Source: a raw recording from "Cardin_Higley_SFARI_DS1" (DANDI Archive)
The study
MeCP2 regulates gene expression; its loss causes Rett syndrome and its excess causes MECP2 duplication syndrome. The authors image large-scale neocortical activity in awake, head-fixed control, MeCP2 knock-down and MeCP2 overexpression mice.

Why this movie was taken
It is one of many recordings collected to compare the groups, and was not chosen for what it shows. Male mouse 103, CRISPR control group. Dorsal neocortex, both hemispheres from above; widefield GCaMP (470 nm excitation) brightens with pooled activity of many cells, blood-flow corrected by the authors. Left: fluorescence, gamma 0.7. Right: dF/F against each pixel's clip mean, -4.0% (black) to +5.5% (white), smoothed. Changes along the midline and rear veins are likely residual blood signal; mottling is noise. 200 frames, 0 to 59.7 s, 0.3 s apart, each averaging 3 raw frames (10 Hz); an excerpt of 32100 raw frames. Every 4th image line used, then interpolated; no motion or bleaching correction added. Spatial scale not recorded; picture may be rotated or mirrored. No stimulus listed. Wheel speed (2 s means): running about 0-8 s, 26-48 s and 56-60 s, near zero about 10-26 s and 50-56 s. Face movement index: about 30-41 during running, 20-29 during stillness.

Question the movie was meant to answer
How does activity across the dorsal cortex vary over the minute, and does it relate to running or face movement?

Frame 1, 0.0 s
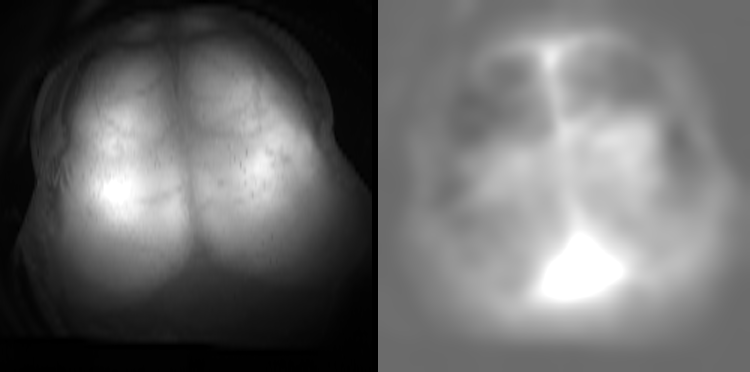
The dorsal neocortex of an awake control mouse is seen from above, with the two hemispheres separated by the midline sinus, the olfactory bulbs in front and the large veins at the rear. GCaMP brightens when calcium enters active neurons, so each point pools the cell bodies, dendrites and axons of many cells, and the indicator smooths activity over hundreds of milliseconds. Callosal connections and shared thalamic and neuromodulatory input normally make the hemispheres vary together. In other mouse work, locomotion and facial movement accompany higher arousal and broad cortical activation, through cholinergic, noradrenergic and motor-related signals. This minute lets us ask whether such coupling appears as this animal runs, stops and runs again without a listed stimulus.

The mouse is now running, and its cortex is unevenly engaged: central territory, probably limb somatosensory and neighbouring parietal cortex, sits above its clip mean in both hemispheres, somewhat more strongly in one, while much of frontal cortex lies near or slightly below its mean. The roughly mirrored pattern fits shared drive to both sides. The saturated wedge where the rear veins meet, and its midline extension, more likely reflect residual blood signal than neurons. Resting fluorescence differences reflect expression and illumination as well as activity, and one frame cannot establish a link to running.

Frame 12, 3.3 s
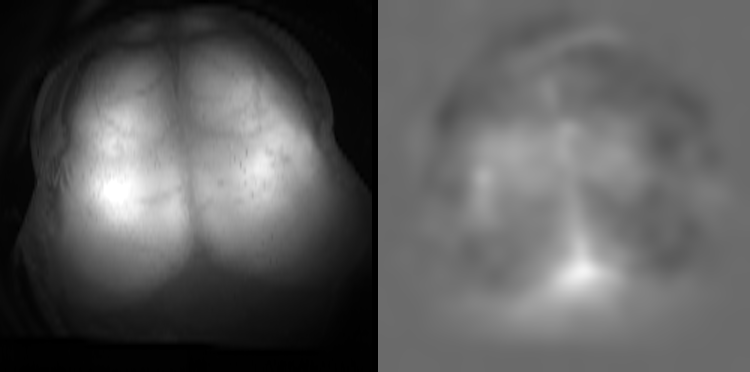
While the mouse keeps running, its cortex does not hold a steady raised state. The central, probably limb somatosensory, signal weakens within about a second, a modest broad rise passes over both hemispheres near 2 s, and the signal then falls again. By 3.3 s central cortex stands slightly above its mean on both sides, while frontal and posterolateral cortex lie near or below theirs. Continued running therefore does not set one fixed level here; stride-related sensory input, whisking or fluctuating arousal could all contribute, but these frames cannot separate them.

The rear venous signal shrinks and swells, and the broad rise near 2 s coincides with a large venous signal, so part of it may be residual blood volume. The central patches persist as the venous signal shrinks, which favours a neuronal contribution. The hemisphere that was stronger at the start no longer leads, so that asymmetry was transient. Instead a narrow lateral spot is emerging at the edge of central territory on the other side. Thin curved bands at the frontal rim fit a minute shift where brightness changes steeply; the vessels over the cortex itself do not move measurably.

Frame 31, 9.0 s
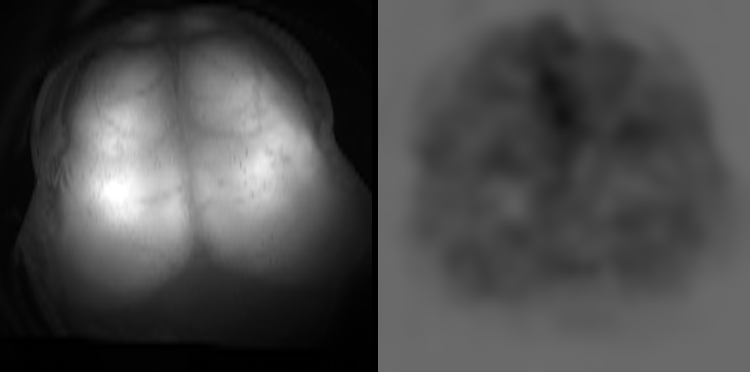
The cortex drops into a widespread low state as the running bout ends. Between 8.4 and 9.0 s both hemispheres go from slightly above their means to about 1.5% below, from frontal to posterior cortex, leaving only a small central patch on one side nearer its mean. Such a synchronous fall suggests that shared drive was withdrawn, probably arousal-related neuromodulation together with limb and motor signals, and a drop within 0.6 s is compatible with calcium clearing after firing declines. Wheel speed is averaged over 2 s, so the order of cortical fall and stopping is unresolved, and one stop cannot show coupling.

Before that, the running cortex kept fluctuating. At 3.6-3.9 s central cortex rose to about 2.5-3% in one hemisphere, twice the level opposite, which suggests an uneven step or whisk. A broader rise at 4.2 s faded within about 1.5 s, and paired central patches, probably limb or parietal cortex, returned around 7.2 s. The frontal midline swings from strongest at 4.2 s to low at 9.0 s, so residual blood signal probably adds to both changes. Lateral cortex also falls, making a purely venous origin less likely.

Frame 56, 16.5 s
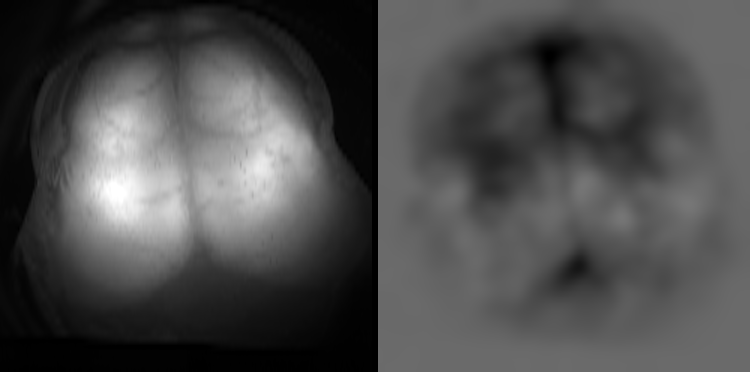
The cortex keeps sinking once the mouse is still; the low reaches every region but is deepest on both sides of central cortex. Paired territories, probably limb sensorimotor cortex, are nearly 4% below their clip means at 10.2 s and at least that low at 12.0-12.3 s, when frontal and posterior cortex are also about 2% or more below. Posterior cortex comes close to its mean only in passing, at 11.4 s mainly in one hemisphere, and again at 15.3 and 16.5 s. Still limbs would remove touch, proprioceptive and motor-related drive from central areas, while the part shared by all regions fits a fall in arousal; both probably contribute.

The low is not constant. Broad dips at 12.3, 13.2, 14.7-15.0 and 16.2 s alternate with partial recoveries at 12.6, 13.8 and 15.3 s, a swing roughly every 1 to 1.5 s. Spontaneous cortical fluctuation therefore probably continues without running, although breathing sampled too slowly could also appear as such a rhythm. The rear veins flip from strongly high at 15.3 s to low at 16.5 s, yet the paired central deficits remain, which argues against a purely venous origin. The frontal midline low is less trustworthy, and slow blood-volume changes after running could still contribute.

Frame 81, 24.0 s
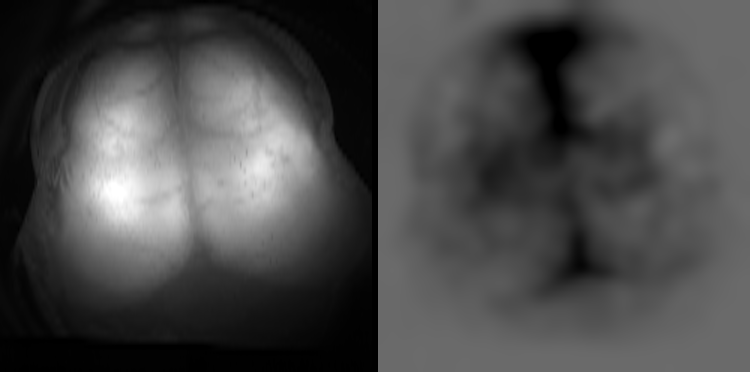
While the mouse stays still, its cortex does not rest at one low level: both hemispheres dip and recover together every second or two. At 16.8-17.1 s paired posterolateral areas, probably visual and association cortex, rise about 1% above their means, with the wheel near zero. Broad dips follow at 17.7, 20.7, 21.9 and 23.4 s, deepest at 21.9 s, when most cortex is over 2% below its mean; at 18.9 s lateral and posterior areas are back at or slightly above their means. With the wheel near zero, changes in running cannot explain these swings. In other mouse work, quiet wakefulness brings slow, synchronised cortical fluctuations, a probable source here, although breathing and small face or posture movements remain possible.

Paired central cortex, probably limb sensorimotor, is low again at 24.0 s, fitting reduced limb-related drive; its deficit lifts with the general recoveries, almost completely at 16.8-17.1 and 19.8-20.1 s, and then returns. The frontal midline stays low throughout, probably through residual blood signal. The rear veins are darker at 21.6 s than at 17.7 s although cortex is less depressed, and darkest at 16.8-17.1 s as posterolateral cortex rises, so venous signal alone does not set cortical level.

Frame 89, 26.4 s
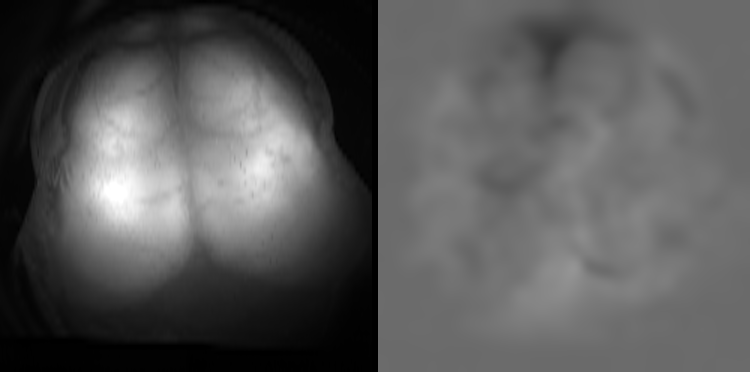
The cortex leaves its low state around the time the mouse begins to run again, but with a relapse on the way. After another broad dip at 24.3-24.6 s, with paired central cortex still low at 24.9 s, both hemispheres recover, and by 25.5 s posterolateral territory, probably visual and neighbouring association cortex, stands modestly above its mean while frontal cortex lags. That rise is lost by 26.1 s, when most cortex is again about 1% low. Within the next 0.3 s frontal and central cortex lift to near or slightly above their means, leaving only a small central deficit on one side.

The second rise fits returning arousal, motor and limb-related drive around running onset, the reverse of the fall at 9 s. Wheel averaging hides which came first. The 25.5 s rise could be preparatory, but it is no larger than the posterolateral rise at 16.8-17.1 s, which no running followed, so another spontaneous swing is at least as likely. The frontal midline low shrinks abruptly too, so residual blood signal probably adds to the frontal lift. Thin curved edges at the margins fit a shift far too small to change the cortical interior by 1%.

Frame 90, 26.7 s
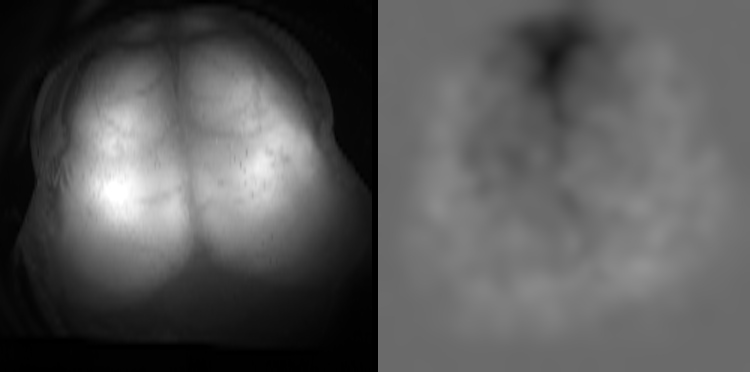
The cortex keeps a modest activation around running onset, and it is strongest around the lateral and posterior margins. Both hemispheres there, probably including visual and lateral sensory cortex, now stand 0.5-1% above their clip means, while medial frontal cortex slips a little below its mean and a shallow central deficit persists on the hemisphere that carried it at 26.4 s. Rising arousal, whisking or self-generated visual input could each favour such a ring, and its presence on both sides suggests shared drive. The increase over 0.3 s is small, though, and resembles swings seen during stillness.

Most of the frontal lift seen at 26.4 s remains: away from the midline, frontal cortex is about 0.5% low, compared with 1.5% low at 26.1 s. The recovery is therefore not confined to posterolateral cortex. The frontal midline low deepens sharply, however, so residual blood signal probably dominates there and may depress neighbouring medial cortex.

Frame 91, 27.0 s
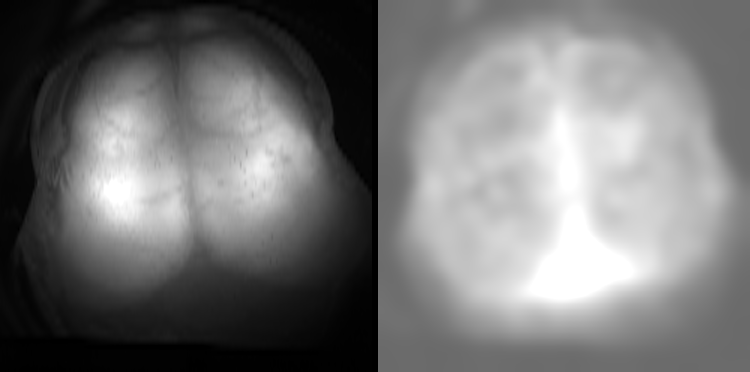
The whole dorsal cortex jumps to a high state as running resumes. Both hemispheres, near their clip means at 26.7 s, stand roughly 3% above them 0.3 s later, from frontal to posterior territory, the largest broad rise described so far. The wheel's 2 s mean is only half its next value, which puts running onset near 27 s if the mouse accelerated abruptly. Fast GCaMP influx during a synchronous burst could produce such a step, and in other mouse work cholinergic and noradrenergic axons across cortex become active with whisking and walking (PMC10238096), so an arousal surge with motor and limb-related drive is a plausible cause. A frontal-central patch, probably sensorimotor, rises most on one side, while the shallow central deficit on the other survives only as a relatively weaker area.

The midline and rear veins saturate in the same step. Large draining veins lose haemoglobin early in locomotion in other mice (PMC11931294), which would brighten them, and calcium-insensitive GFP also brightens by about 1% at locomotion onset (PMC12119086). Residual blood signal may therefore inflate the cortical rise. Whether the rise persists as the veins change will help separate these.

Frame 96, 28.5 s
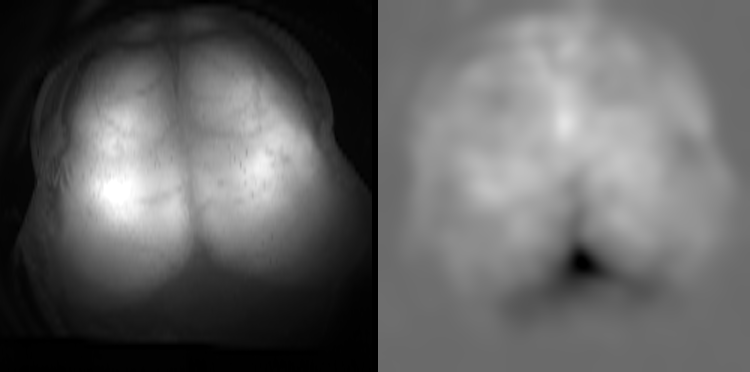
The cortex answers resumed running with a burst lasting about a second rather than a sustained plateau, and the burst becomes centred on paired central territory. Both hemispheres stay broadly high through 27.9 s, about 3.4% above their means, while central patches, probably limb somatosensory or parietal cortex, strengthen from 27.3 s to about 5%, including on the side that carried the deficit. That shift fits a brief arousal surge joined by limb-related input as stepping begins. The signal then falls by 28.2 s and is only modestly above its mean at 28.5 s, a decline compatible with firing subsiding and calcium clearing while running continues.

The rear veins lose most of their excess by 27.6-27.9 s and fall far below their mean by 28.2 s, yet cortex remains high in between. This persistence weakens the concern that venous signal produced most of the rise, though the initial jump may still be inflated. Delayed blood-volume increase could darken the veins and exaggerate the later cortical decline.

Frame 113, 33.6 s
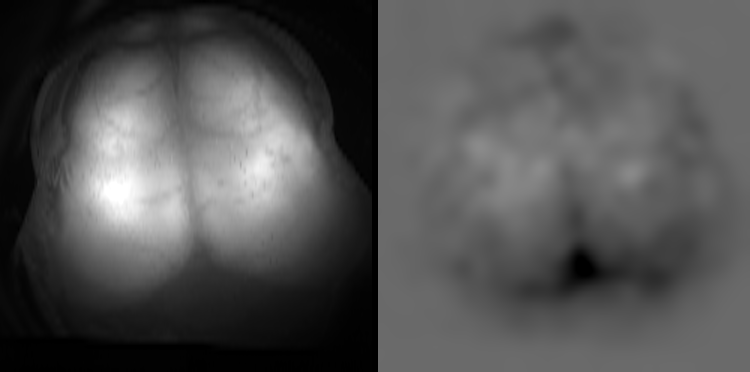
The cortex's response to running comes in two surges before it fades. After the first burst, activity falls to about 1% above the mean at 28.8 s; it then climbs again, and at 29.7 s both hemispheres stand about 2% high, with paired central patches, probably limb somatosensory or parietal cortex, at about 4%. By 30.3 s the rise is concentrated in those patches, and by 31.2 s most cortex is close to its mean, while the mouse keeps running. A renewed arousal pulse or a burst of limb-related input could drive the second surge. In other head-fixed mice the widespread rise at spontaneous running onset shrinks in steady walking and leaves somatosensory cortex most raised (PMC10120783), which fits the central patches outlasting the rest. Another modest broad rise at 32.4 s shows that fluctuations continue. At 33.6 s central cortex keeps only a faint advantage while frontal and posterior cortex dip below their means.

The rear veins swing from very low to saturated and back to near their mean between 28.5 and 30.3 s, too fast for the delayed blood-volume rise I proposed; venous pressure fits better. They may inflate the second surge near 29.4 s and deepen the posterior dip at 33.6 s, but the paired patches at 30.3 s persist without venous excess.

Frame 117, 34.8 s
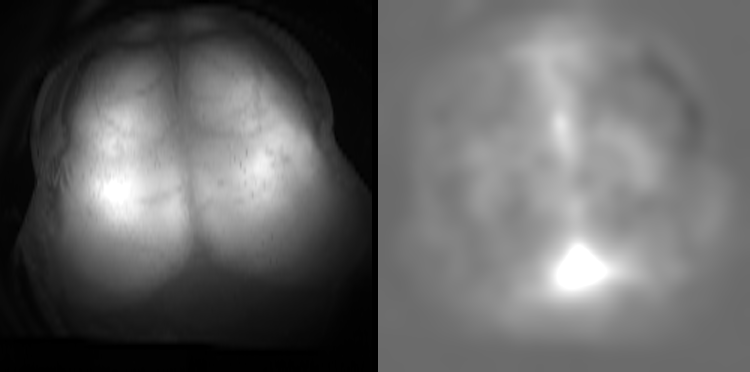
The running cortex makes only a small recovery from its dip. Posterior territory sinks further at 33.9 s, frontal and central cortex lift slightly by 34.2 s, and by 34.5 s most of both hemispheres sits just above its clip mean. At 34.8 s it is still only modestly raised, with faint paired central bands, probably limb somatosensory or parietal cortex. This resembles earlier fluctuations during running and could reflect arousal, whisking or limb input, rather than a second onset-like burst.

The rear veins, by contrast, go from far below their mean at 34.2 s to saturated by 34.8 s, with the midline rising too. This is too fast for local activity-driven dilation, so a venous pressure or volume shift is likelier. A dark curved frontolateral edge on one side fits only a minute shift at the steep rim, too small to change the cortical interior noticeably. Because cortex barely follows, venous saturation alone need not produce a 3% cortical rise, which strengthens a neuronal contribution to the 27.0 s jump. The apparent front-to-rear recovery probably partly reflects the venous low lifting from posterior cortex.

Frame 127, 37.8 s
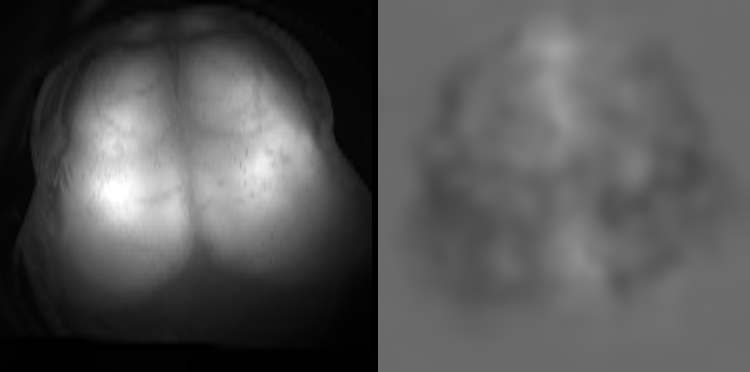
The cortex dips slightly below its mean across lateral and posterior territory although the mouse is still running, so running does not keep every region raised. The paired central bands, probably limb somatosensory or parietal cortex, fade by 35.7 s. A modest broad rise follows at 36.3 s, strongest in posterolateral cortex, probably visual and association areas, of one hemisphere. Most cortex is back near its mean by 37.2 s, and by 37.8 s the lateral margins are about 1% low and posterior cortex about 0.5% low, while medial frontal cortex and a small central spot on one side are spared. Averaged over cortex the dip is about 0.4%, several times shallower than the lows of stillness, and central cortex lacks the deep paired deficit seen there.

The dip on both sides suggests that shared drive has waned a little, perhaps through an arousal fluctuation or less whisker-related input, though overall face movement stays high during running. The rear veins fade and re-brighten between 34.8 and 35.7 s with little cortical change, and stand only slightly above their mean at 37.8 s. Venous signal spreading into cortex therefore explains this dip poorly, although a slower blood-volume change within cortex remains possible.

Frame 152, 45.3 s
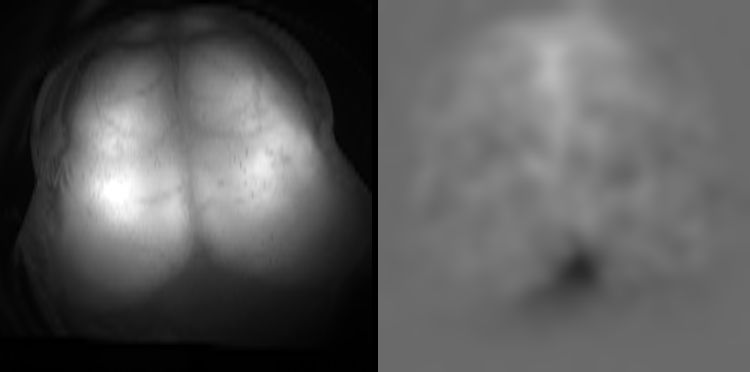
The running cortex recovers from its shallow low, then stays near its clip mean apart from one modest broad rise. At 39.0 s the low has narrowed to paired posterolateral territory, probably visual and neighbouring association cortex, while central cortex of one hemisphere stands slightly above its mean. A general fall in arousal, which I favoured at 37.8 s, explains this regional pattern less well than reduced visual or association drive. At 39.3 s the posterior deficit deepens to about 1-2% as the rear veins plunge, so residual blood signal probably exaggerates it for a moment; it has largely lifted by 39.9-40.2 s. Both hemispheres rise together by about 1% at 42.6-43.5 s and are back near their means by 44.1 s, again without a plateau, though running continues.

The rear veins are near or below their mean during most of the 42.9 s rise and above it at 41.4 s, when cortex is barely raised, so venous signal does not explain that rise. The frontal midline stays high here, whereas it stayed low during stillness. That suggests a slow, running-related blood-volume or pressure change, although medial frontal activity may contribute.

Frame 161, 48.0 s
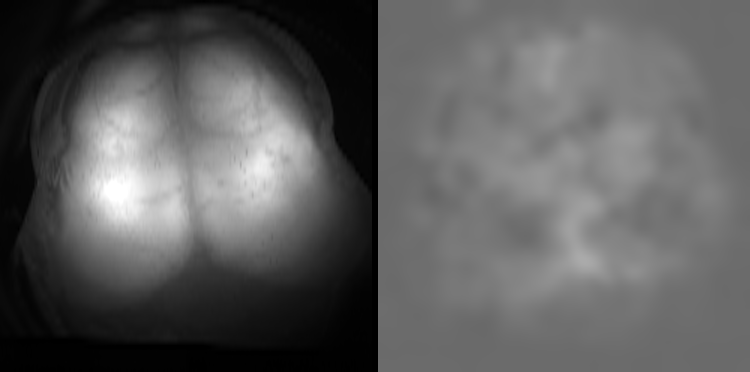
The running cortex splits front from back late in the bout, with a brief activation mainly in one hemisphere. Frontal cortex is modestly raised through 46.2 s, lapses to near its mean at 46.5 s and recovers by 46.8 s, while posterior medial cortex dips. By 47.1 s a lateral spot, probably whisker, face or forelimb somatosensory cortex, brightens on one side, and by 47.4 s a band joins it to medial frontal, probably motor, cortex, with only a weaker counterpart opposite; by 47.7 s the counterpart is almost as strong. Such a pattern suggests sensorimotor coupling during an uneven whisk, step or postural adjustment, with the other side following, rather than arousal alone, which should engage both sides more equally.

A dark frontolateral edge on the same side at 46.8 and 47.1 s fits a minute shift at the steep rim, but one far too small to produce a band about 2% high. The posterior low at 47.4 s outlasts the rear-vein low. By 48.0 s most cortex is near its mean, without the widespread fall seen at 9 s; wheel averaging leaves the exact stop uncertain.

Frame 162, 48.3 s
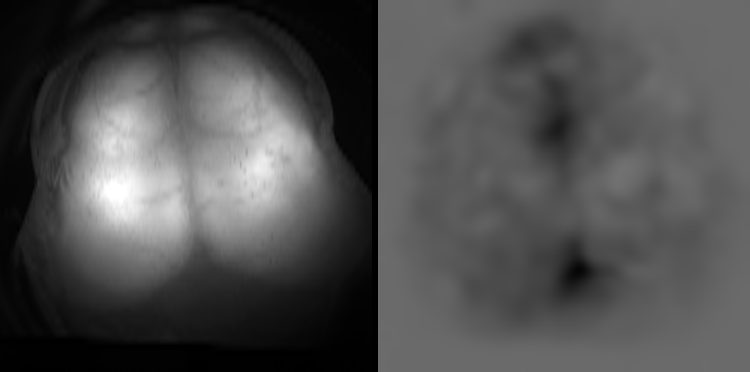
The cortex slips from near or slightly above its clip mean to slightly below it as the running bout ends, so the widespread fall I thought absent at 48.0 s may only have been delayed. Both hemispheres drop together by a little over 1% in 0.3 s, which fits a loss of shared arousal or motor drive around stopping, though it is shallower than at 9 s and similar to swings seen during running. Central territory, probably limb somatosensory or parietal cortex, stays near its mean, more clearly in one hemisphere; limb-related activity or calcium not yet cleared could hold it up.

The frontal midline and rear veins fall far more steeply in the same step. Activity-driven vessel changes are too slow for this, so a venous pressure shift is likelier, and it may add to the cortical drop. The speed also weakens my suggestion at 45.3 s that the midline's running-related change is slow.

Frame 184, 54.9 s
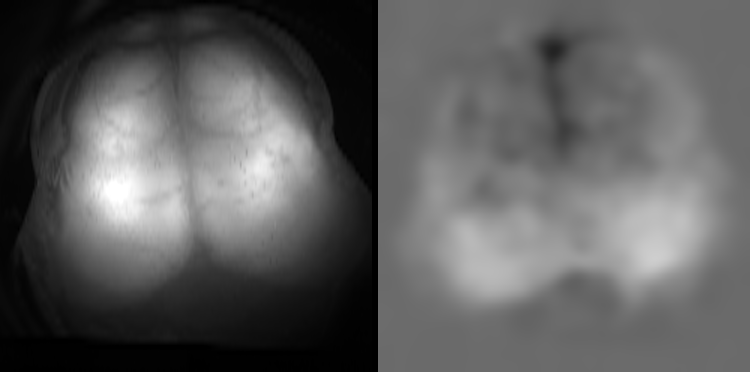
The cortex repeats its pattern for stillness, then activates strongly at the back before the wheel registers running. The fall at 48.3 s continues until most of both hemispheres is about 1.7% below its mean at 49.2 s, as broad as the first stop. From 49.2 to 54.3 s paired central territories, probably limb sensorimotor cortex, are low in both hemispheres, deepest at 49.8 and 51.3 s and shallowest near 53.1 s, while posterior cortex recovers closer to its mean. This second central low around stopping strengthens the link to lost limb-related drive, and its varying depth again shows spontaneous fluctuation.

Posterolateral cortex, probably visual and association areas, begins to rise at 54.6 s, first in one hemisphere, and by 54.9 s stands roughly 2-3% above its mean on both sides, while central and frontal cortex only return near theirs. The rear veins are near their mean, so venous signal explains this poorly. Large cortical activation therefore does not require measured running. Weaker posterolateral rises came at 25.5 s, near running onset, and at 16.8-17.1 s, deep in stillness, so preparation is possible but a spontaneous or visually driven event is at least as likely.

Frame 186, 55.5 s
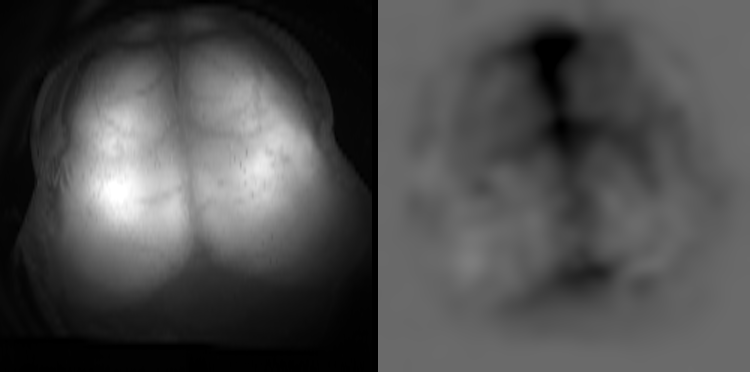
The posterior activation proves brief, collapsing before the wheel registers running. Posterolateral cortex, probably visual and association areas, drops on both sides from roughly 2-3% above its clip mean to about half that by 55.2 s and near its mean by 55.5 s, leaving a faint remnant laterally on one side. Such a fall fits a synchronous burst ending and calcium clearing. It looks less like a build-up sustained into running, so a spontaneous or visually driven event gains ground, although a short arousal pulse before movement remains possible.

Frontal and central cortex sink about 1% below their means as the midline and rear veins darken steeply. A dark branch runs from the midline into central cortex of one hemisphere, probably along a surface vein, so blood volume, venous pressure or slight movement likely exaggerates the decline there. The posterolateral fall begins away from these vessels, favouring a neuronal contribution.

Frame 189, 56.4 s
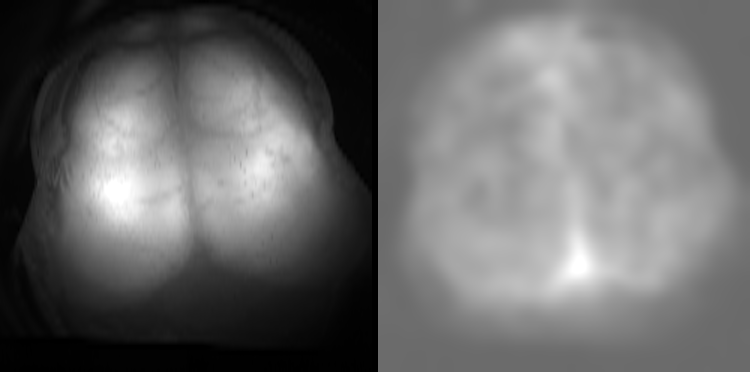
The whole dorsal cortex jumps to a high state around the start of running, repeating the step at 27.0 s. At 55.8 s the posterior burst has gone and most cortex is slightly below its clip mean. Frontal cortex and one posterior territory edge up by 56.1 s while paired central areas, probably limb sensorimotor cortex, lag. Within the next 0.3 s both hemispheres stand roughly 2% above their means. A second broad rise near running onset strengthens the link to locomotion, probably through an arousal surge. The low between them separates this rise from the earlier posterior burst, making that burst less likely to be its gradual build-up.

The rise is nearly uniform, without a paired central peak, so limb-specific input is not yet evident. The rear veins' simultaneous saturation suggests that venous volume or blood-correction error inflates it; movement across the image is too small to do so. The wheel's 2 s mean is already close to its running level, so running began near the start of that interval, within a few tenths of a second of the cortical jump, but their order remains unresolved.

